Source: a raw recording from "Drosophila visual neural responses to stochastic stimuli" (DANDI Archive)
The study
The authors image neurons of the motion-detection circuit in the optic lobe of living fruit flies during visual stimulation. They alter ion channel expression in single cell types to ask how the timing of excitatory and inhibitory inputs relates to the speed tuning of motion detection.

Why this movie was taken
It is one of many recordings in the collection, a control (Tm3_GC6f, female, no manipulation listed) alongside flies with slowpoke potassium channel RNAi or overexpression in Tm3. Tm3 cells are excitatory medulla inputs to the direction-selective T4 cells. They carry GCaMP6f (brighter when calcium rises), imaged by two-photon at 930 nm. One grey fluorescence panel; no structures are labelled. The clip runs 0 to 59.69 s in 195 frames, about 0.31 s apart, each averaging 4 raw frames (6637-7416 of 10105). Times assume 13 Hz; the series header says 3 Hz, taken as an error. Averaging hides faster changes. Contrast is fixed, with 1 px smoothing and 2x enlargement. Frames appear already motion-corrected, so jumps or black margins may occur; bleaching is uncorrected. Stripes or uniform flicker are probably stray stimulus light. Scale, orientation and the stimulus shown are not recorded. The clip was not chosen for its content and may be uneventful.

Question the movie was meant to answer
How does calcium in unmanipulated Tm3 neurons vary over time during a visual stimulus session, and where in the field?

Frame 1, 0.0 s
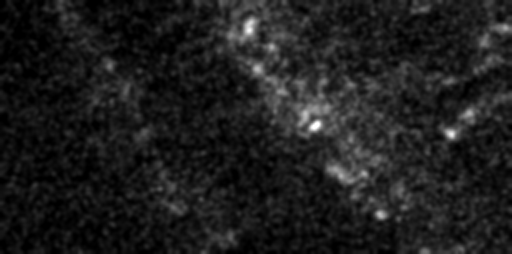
Tm3 neurons carry brightness-increment (ON) signals through the fly's medulla. In other work, the lamina cell L1 releases glutamate onto Tm3 and quiets when light brightens, so Tm3 depolarizes. That sign inversion is spread over several synapses and uses both glutamate-gated (GluClα) and GABA-gated (Rdl) chloride channels (PMC6845231). Calcium then probably enters through voltage-gated channels and drives release onto T4 dendrites in layer M10, where Tm3 input is most likely cholinergic and excitatory (PMC5435463). T4 compares this excitation with differently timed inputs from neighbouring columns to compute motion direction. Slowpoke, a calcium-activated potassium channel, should help repolarize the cell and so shape the timing of its signal. This control fly shows Tm3 calcium with that channel unmanipulated.

At the start, most Tm3 neurites are dim, holding either low calcium or too little GCaMP6f to stand out from noise. An oblique band of dim neuropil contains a few bright puncta, probably synaptic swellings of separate columnar cells in one medulla layer. A fainter, roughly parallel band may be another Tm3 arbor layer, since Tm3 has been recorded in layers M1, M5 and M9/10 (PMC6845231). The thin processes on the opposite side of the main band may be connecting neurites; neither can be assigned without orientation. The brightest punctum could be an active terminal or simply one with more indicator, since a single frame cannot separate calcium from expression.

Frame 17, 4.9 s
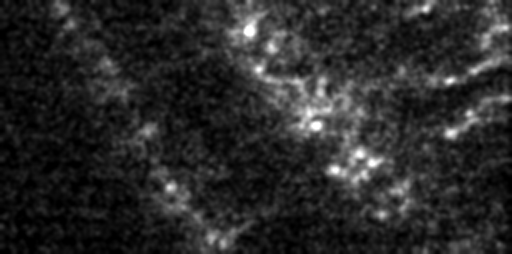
Tm3 calcium probably rises three times within five seconds, in many columns at once. Both arbor bands and the connecting processes brighten near 1.5 s, again near 3.4 to 3.7 s, and most strongly at 4.9 s, with dips at about 2.2 to 2.8 and 4.0 to 4.3 s. The first two rises are not small: the cluster of swellings farther along the main band reaches about 85% of its 4.9 s brightness in each. Such shared, repeated timing would fit columns seeing brightening together, with inhibition lifted and calcium entering both arbor layers each time.

The stimulus itself probably changes near the end. Stray light in the empty background varies from frame to frame until about 4.3 s, then settles into fine horizontal stripes from 4.6 s, so the screen seems to enter another state just as the third rise peaks.

The structures do not change in proportion. One connecting process brightens along its length at 4.9 s, while the end swelling of its neighbour is about as bright as at 4.0 s. The brightest punctum in the main band also stays visible in dim frames. Both swellings probably hold abundant indicator or sustained calcium, and the display clips their brightest parts.

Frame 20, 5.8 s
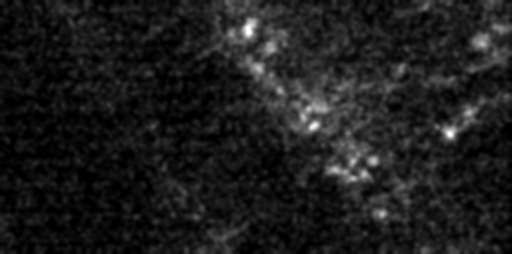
Tm3 calcium probably falls back across many columns within about a second, ending the shared rise at 4.9 s. The fall follows a change on the screen: the fine stripes of stray light that appeared at 4.6 s persist, and all the arbors are dim about 1.2 s later. That order makes loss of visual drive the likeliest cause, though which screen state is brighter is not known. The parallel band weakens first, already dimmer at 5.2 s and almost lost by 5.8 s, while the main band's fine neurites persist through 5.2 s and then fade. As drive ends, inhibition would return, calcium channels close, and pumps and exchangers clear the calcium. Slowpoke could help repolarize the membrane, but one control decay cannot show its share, and GCaMP6f's own unbinding slows the visible fall.

The decline is uneven. One connecting process fades along its length while its neighbour's end swelling stays bright, and a rounded spot near the first stands out as its surroundings dim. Swellings probably hold more indicator, so they stay visible after thin neurites have sunk into noise. Focus could add to such differences, so the earlier fading of the parallel band need not mean its arbors clear calcium faster.

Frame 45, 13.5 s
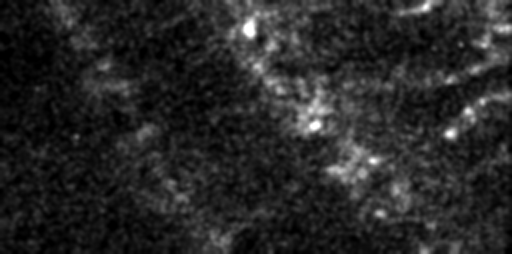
Tm3 calcium probably stays low for about three seconds and then returns in steps. The arbors are dim from 7.1 s, recover partly at 9.8 s, sink to a low at 11.7 s, jump at 12.3 s, dip again at 12.9 s and climb strongly by 13.5 s. Both bands and the connecting processes make these moves together, which fits recurring drive to many columns better than one isolated response.

The stray-light stripes disappear at about 9.5 s, nearly five seconds after they came on, and the background again varies from frame to frame. The first partial recovery follows within about 0.3 s, so the low spell matches one screen state and the renewed activity the other. The stepped return suggests that the second state contains several changes in light instead of one steady step.

At 13.5 s the parallel band resolves into separate patches, as expected of columnar arbors, and the curved connecting process is bright along its beaded length. Graded depolarization spreading between layers could open calcium channels along it. The central main-band swelling is relatively dim amid brighter neurites at 9.8 s and brighter as they fade at 11.1 s, so small local differences in calcium or focus remain.

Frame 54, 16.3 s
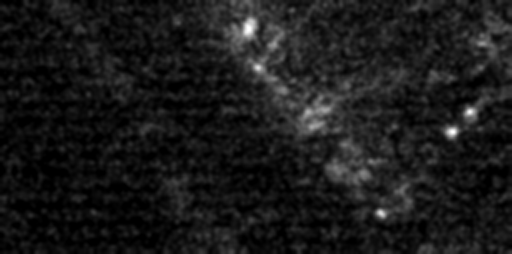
Tm3 calcium probably peaks across many columns at about 14.2 to 14.5 s, then declines in two stages. Both arbor bands and the connecting processes brighten together at the peak. They lose more than half of that rise by 15.1 s, hover at a lower level until 16.0 s, and drop to a low at 16.3 s, when the parallel band is almost lost and the main band's fine neurites are dim. GCaMP6f typically releases calcium within several hundred milliseconds, so unbinding could account for much of the first stage but not the pause.

The stray-light stripes return gradually, from about 14.5 s, and are clear from 16.0 s, much as they came on before the fall after 4.9 s. The repeat supports loss of visual drive as the main cause, with some drive perhaps lasting until the screen has fully changed.

The curved connecting process loses signal along its shaft while two swellings stay bright. Thin neurites could clear calcium faster because they have more membrane per volume, whereas swellings may hold more indicator. In the main band, the central swelling drops at 16.3 s while the swelling at the band's far end keeps its brightness, so the decline is not uniform; a brief focus change is possible.

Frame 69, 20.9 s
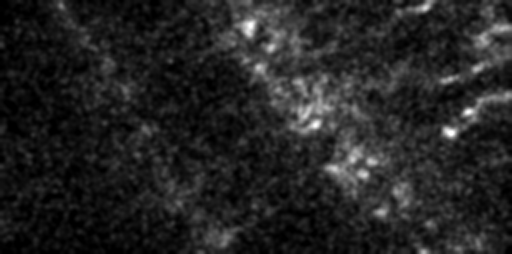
Tm3 calcium probably stays low for about three seconds, then rises across many columns between 19.4 and 20.9 s. The lull spans the striped screen state, and the stripes vanish at about 19.7 s, roughly ten seconds after their previous disappearance. The largest step follows about one second later. A repeating stimulus with alternating halves of about five seconds is therefore a better explanation than chance focus drift.

At 20.3 s the curved connecting process regains some signal along its shaft, and the arbors have begun to recover by a similar fraction. By 20.9 s several neighbouring processes stand out, the main band's fine neurites fill in around their swellings, and the parallel band returns as a faint line. Depolarization seems to open calcium channels along the connecting neurites and in both arbor layers at about the same time, to within one frame.

During the lull, the central main-band swelling stays visible while its neurites are dim, suggesting abundant indicator or sustained calcium. It is probably the swelling that dropped at 16.3 s, so its return within a frame or two means that drop was brief, from focus or noise. The rise brings no obvious sideways displacement of the main swellings.

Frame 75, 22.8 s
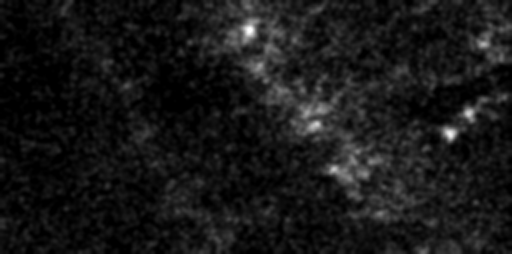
Tm3 calcium probably flickers up for about a second, dipping at 21.2 s, peaking across many columns at 21.8 s, then falling in both arbor layers by 22.8 s. At the peak the main band's branches stand out around their swellings, and a faint neurite appears to link the band to one of the connecting processes. That continuity supports reading these processes as neurites of the same columnar cells, carrying depolarization to or from the arbor.

This fall differs from those after 4.9 and 14.5 s. The stray-light stripes do not return, and the background keeps varying from frame to frame, so the screen is probably still in its changing state. Most of the fall comes by 22.2 s, compatible with a brief decrement in light within that state and GCaMP6f releasing its calcium. Tm3 would then be following individual light changes as well as the overall alternation.

The curved process again loses signal along its shaft while its two swellings stay bright. This repeat fits faster clearance in thin neurites or more indicator in swellings, but thin neurites would also fade first with defocus. The central main-band swelling weakens with its neighbours and stays weak at 22.8 s.

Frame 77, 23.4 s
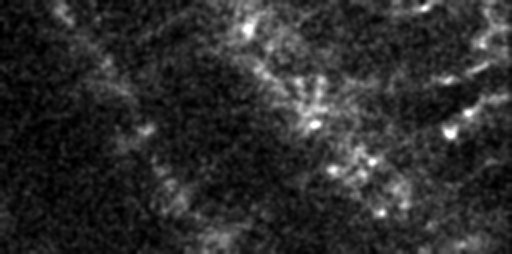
Tm3 calcium probably rises again across many columns within about 0.6 s, less than two seconds after the 21.8 s peak. By 23.4 s both arbor bands and the connecting processes are brighter. Several swellings and upright branches stand out in the main band, and the parallel band returns as separate patches. The stray-light stripes are still absent, so this second burst falls within the same changing screen state. That fits repeated brightenings inside it, with calcium entering along the whole cell faster than it is cleared.

The neurites do not all rise by the same amount in the first frame. At 23.1 s the straighter connecting process has already brightened along its length, while its curved neighbour has a dimmer shaft and inner swelling, which recover by 23.4 s. Neighbouring columns could receive the brightening at different moments, as expected if something moves across their receptive fields. A one-frame difference in one pair of neurites is also within the range of noise or focus change, so the delay remains doubtful.

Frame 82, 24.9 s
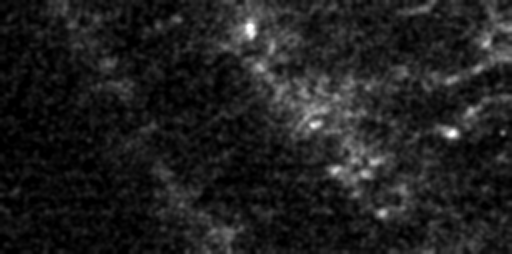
Tm3 calcium probably stays high until 23.7 s, then declines by about half across many columns over the next 1.2 s. The upright branches of the main band stand out most at 23.7 s, weaken from 24.0 s and are indistinct by 24.9 s, while the parallel band's patches fade too. The connecting shafts and the arbors both keep a middling signal at 24.9 s, so the cells have not yet returned to their low level.

The shared fall again fits waning drive, with inhibition returning and calcium being pumped out. It starts within the changing screen state and is still under way when the stray-light stripes return at about 24.6 s, ten seconds after their previous return. A light decrement may therefore begin the decline and the switch to the striped state continue it.

The brightest punctum stays bright throughout, again suggesting abundant indicator or sustained calcium, while the central swelling fades along with its neurites. The curved process keeps a visible shaft while its inner swelling dims and its end swelling stays bright. A fading swelling beside a visible shaft shows that faster clearance in thin neurites cannot explain every difference; local calcium, noise or small focus shifts must add to it.

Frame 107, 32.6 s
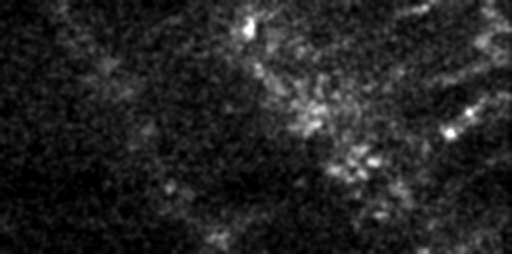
Tm3 calcium probably completes its fall by 25.5 s, stays low for about four seconds, then rises across many columns from 29.5 s. Both arbor bands are dim through the lull, apart from a small recovery of the main band near 27.1 to 27.7 s. The stray-light stripes vanish at about 29.5 s, and both bands and the connecting processes begin to brighten with the change. They lose this first gain for one frame at 30.2 s, regain it at 30.5 to 30.8 s, and by 32.6 s the main-band cluster again resolves into several bright swellings and the parallel band into patches. This is the third disappearance of the stripes, each about ten seconds apart and each followed by rising calcium, so visual drive is now the likeliest cause.

Arbors and connecting neurites recover together. At 29.8 s both have regained about a third of their range, and the straighter process that still shows at 30.2 s is simply less affected by the brief dip. The central swelling weakens at 30.2 s and stays less distinct at 31.4 s as neurites around it brighten, which suggests a small focus change there. Its earlier steadiness is therefore weak evidence for sustained calcium.

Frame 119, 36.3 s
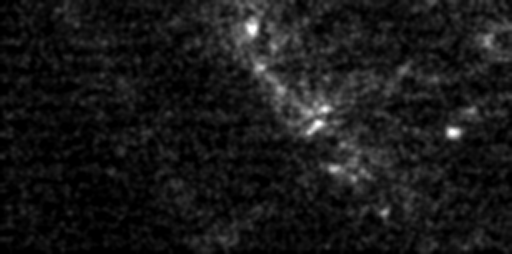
Tm3 calcium probably stays raised across many columns until about 34.8 s, interrupted by a dip at 33.8 s, then falls in both arbor layers by 36.3 s. At the dip the main-band cluster, the parallel band and both connecting processes all weaken together, and all partly recover by 34.8 s. Several light changes within one stimulus half could produce this, as with the separate bursts after 20.9 s; nothing here requires different columns to lose drive at different times.

The stray-light stripes return at about 34.8 s, ten seconds after their previous return, and the final fall follows over roughly 1.2 s. The parallel band is almost lost by 35.7 s and the connecting shafts by 36.3 s. That sequence fits the end of visual drive, with inhibition returning as calcium is cleared.

The curved process's end swelling stays bright as its shaft and inner swelling fade. Meanwhile, the central main-band swelling remains bright, then becomes an oblique streak beside a newly sharp neighbour at 36.3 s. Calcium decline alone would not reshape it, and the tissue is slightly displaced sideways at that moment, so a little motion probably adds to the final loss without causing it.

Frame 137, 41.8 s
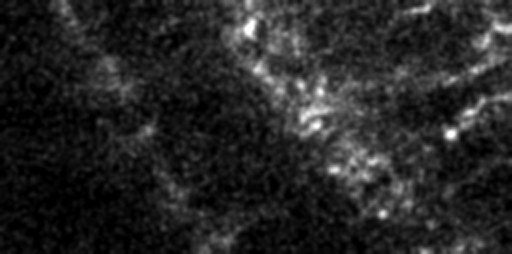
Tm3 calcium probably stays low for about four seconds, then climbs abruptly across many columns from 40.9 to 41.8 s. A small shared rise at 40.0 s is lost by 40.3 s, the main step comes at 40.9 s, a partial dip follows at 41.2 s, and by 41.8 s the main-band cluster resolves into beaded branches, the parallel band into patches, and several connecting processes are bright along their length.

This is the fourth time that calcium has risen after the stray-light stripes vanish, here at about 39.7 s after 9.5, 19.7 and 29.5 s. The system is therefore following a visual stimulus that repeats about every ten seconds, with several smaller rises inside each active half. Whether the active half is brighter, moving or flickering is not known, so ON drive remains an inference from what Tm3 is known to prefer.

The curved process's shaft and the arbors reach a similar fraction of their range at 40.0 s and fall together at 40.3 s, so calcium does not visibly appear in the neurites first. The central swelling is compact again by 37.2 s, so its streak at 36.3 s was probably motion or focus. It stays in place as surrounding neurites brighten, making a focus shift a weak explanation for this rise.

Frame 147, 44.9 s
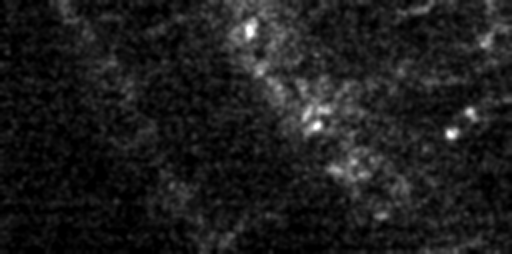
Tm3 calcium probably stays raised across many columns for about 2.5 s, with a dip at 42.2 s, then falls in both arbor layers and the connecting neurites between 44.3 and 44.9 s. The parallel band is at its brightest for this interval at 44.3 s and the main-band cluster is still strong, although the straighter connecting process has already weakened. Most of the cells' calcium therefore stays up until the screen changes.

The stray-light stripes return at about 44.6 s, ten seconds after their last return, and the drop comes within one or two frames. It is quick enough for inhibition returning, calcium being cleared and GCaMP6f unbinding, and it again ties the low spells to the striped screen state.

The curved process again loses its shaft while both swellings stay bright. Having recurred several times, this pattern deserves more weight than I gave it at 24.9 s: swellings probably hold more indicator or clear calcium more slowly, although display saturation could hide a fall in the brightest parts. The central swelling and brightest punctum stay compact and in place, so calcium decline is the likelier main cause here. Defocus could still remove thin shafts first.

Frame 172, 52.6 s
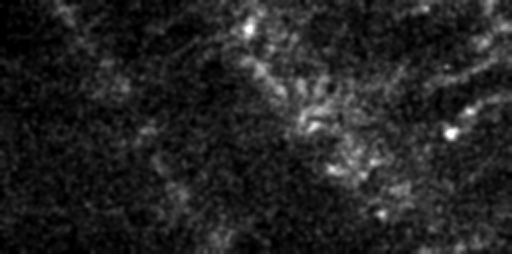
Tm3 calcium probably stays low for about four seconds, reaching its lowest near 48.6 s, then rises across many columns from 50.2 s. The stray-light stripes vanish at about 49.5 s, and by 50.5 s the main-band cluster, the parallel band and the connecting processes have all stepped up. They stay raised through 52.6 s apart from a shallow dip near 52.0 s, when upright branches, parallel-band patches and the straighter process still stand out from the lull. This is the fifth rise to follow the stripes' disappearance at ten-second intervals, so repeated visual drive, with inhibition lifting in many columns together, is far likelier than random focus drift.

The curved process's shaft and the arbors recover together: both have regained about a third of their range at 50.2 s and two thirds at 50.5 s. The whole cell seems to fill with calcium within one frame interval, as expected of short neurites carrying graded depolarization.

At 48.6 s the curved process's inner swelling fades with its shaft and its end swelling weakens, so swellings also follow the decline, only less deeply. The central swelling dims too, then looks like an oblique streak at 52.6 s as neighbouring neurites brighten, so some focus shift, motion or frame noise persists.

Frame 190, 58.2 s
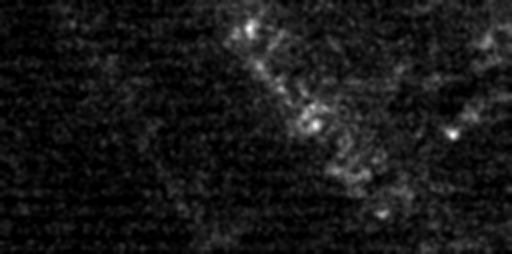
Tm3 calcium probably peaks twice across many columns, at 53.2 to 53.5 s and again at 54.8 s, with a clear dip between them near 54.2 s, then declines to a low by 56.3 s. At both peaks, upright branches and several main-band swellings stand out while the parallel band forms patches. In the dip the bands and both connecting processes all weaken and then return, which fits separate light changes within one active half of the stimulus.

The stray-light stripes return at about 54.5 s, and the second peak comes just after, as happened near 4.9 s. The parallel band and the curved process's shaft fade markedly by 55.4 s, recover slightly at 55.7 s, and are lost by 56.3 s along with the main band's fine neurites. This fits visual drive ending and calcium being cleared, about ten seconds after the fall near 44.9 s.

The curved process's inner swelling outlasts its shaft until 57.2 s, then dims by 58.2 s while the end swelling persists. The shaft itself reappears for one frame at 57.8 s, and the straighter process brightens slightly near 56.9 s, so noise, motion or local calcium changes limit what these small differences say about clearance. The central swelling stays in place, making defocus a weak explanation for the shared decline.

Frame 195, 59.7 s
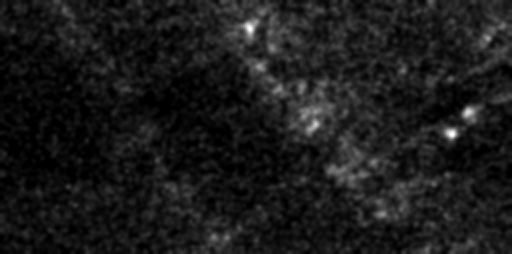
Tm3 calcium probably stays low in both arbor bands and the connecting neurites through the end of the movie at 59.7 s. In the last frame the main-band cluster is still dim and diffuse, the straighter process is only a faint thin line, and most of the curved process's shaft is dim, with almost no signal between its two swellings. Only the inner swelling has clearly brightened, after dimming at 58.2 s. One swelling in one frame is not a new rise, and could reflect local calcium, noise or focus.

The stimulus probably does change at the end: the stray-light stripes disappear and the background brightens slightly at 59.7 s, about ten seconds after the stripes last vanished. Earlier calcium rises followed that change by up to about a second, so the movie stops before Tm3 would be expected to respond.

Overall, this control fly's Tm3 signal rises and falls together across columns, arbor layers and neurites, in time with an alternation on the screen. Without the stimulus record, the feature that drives it and slowpoke's share in ending each response cannot be identified.

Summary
Tm3 neurons carry brightness-increment (ON) signals through the medulla. In other work, light lifts inhibition on Tm3 through glutamate- and GABA-gated chloride channels (PMC6845231), so Tm3 depolarizes, calcium enters, and acetylcholine excites T4. Slowpoke should help end each depolarization. GCaMP6f reports calcium here, not voltage or release.

Calcium probably rose and fell together in both arbor bands and the connecting neurites, in a cycle of 10.0 s that accounts for about half of the signal's variance. Each cycle had an active half of about five seconds, ending near 5, 15, 25, 35, 45 and 55 s, and a quiet half. Within active halves the signal rose several times, for example at 1.5, 3.7 and 4.9 s, and tended to be highest late in the half.

The cycle follows the screen. Fine horizontal stripes of stray light appear near 4.6, 15, 24.6, 34.8, 44.6 and 54.5 s and vanish about five seconds later. Calcium is high while they are absent and is usually low within one to two seconds of their return. Stray light itself is too weak to explain the brightening.

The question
Largely answered. Tm3 signal varies with the stimulus alternation throughout the field. Averaged over cycles, and without removing background, brightness in active halves is about 1.7 times that in quiet halves in the parallel band and thin connecting shafts, about 1.4 times in the main-band cluster, and only 1.15 times in the curved neurite's end swelling, where display saturation hides some change. Arbors and connecting neurites show no lag that 0.31 s frames can resolve. Three other control recordings show the same 10 s calcium cycle.

The movie does not say what the screen showed. Stray light fluctuates more from frame to frame in the active half, which suggests moving or flickering light, but ON drive remains an inference. Focus changes may add to single-frame differences; sideways motion was small and did not follow the signal. All intervals depend on the assumed 13 Hz. A cycle of exactly 10 s at that rate, against 43 s at 3 Hz, weakly supports 13 Hz.

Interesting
1. Tm3 calcium is locked to a screen alternation recoverable from stray light. Link to the stimulus: fairly sure; which feature drives it: unsure. Align traces to the stimulus record.

2. Calcium tends to build or return late in the active half. In other work, the parallel ON cell Mi1 answers a 5 s flash with a transient that decays to a plateau within 2 s (PMC6845231). Repeated brightenings, as from moving or flickering patterns, would explain the difference. Pattern: moderately sure; cause: unsure. Compare full-field steps with moving patterns in the same fly.

3. Some shared dips inside active halves, such as 33.8 and 54.2 s, recover within about 0.3 to 0.6 s. They could be Tm3 following individual light decrements or brief focus changes, since thin structures dim most in both. Low confidence. Co-express a calcium-insensitive red marker and image at full frame rate.

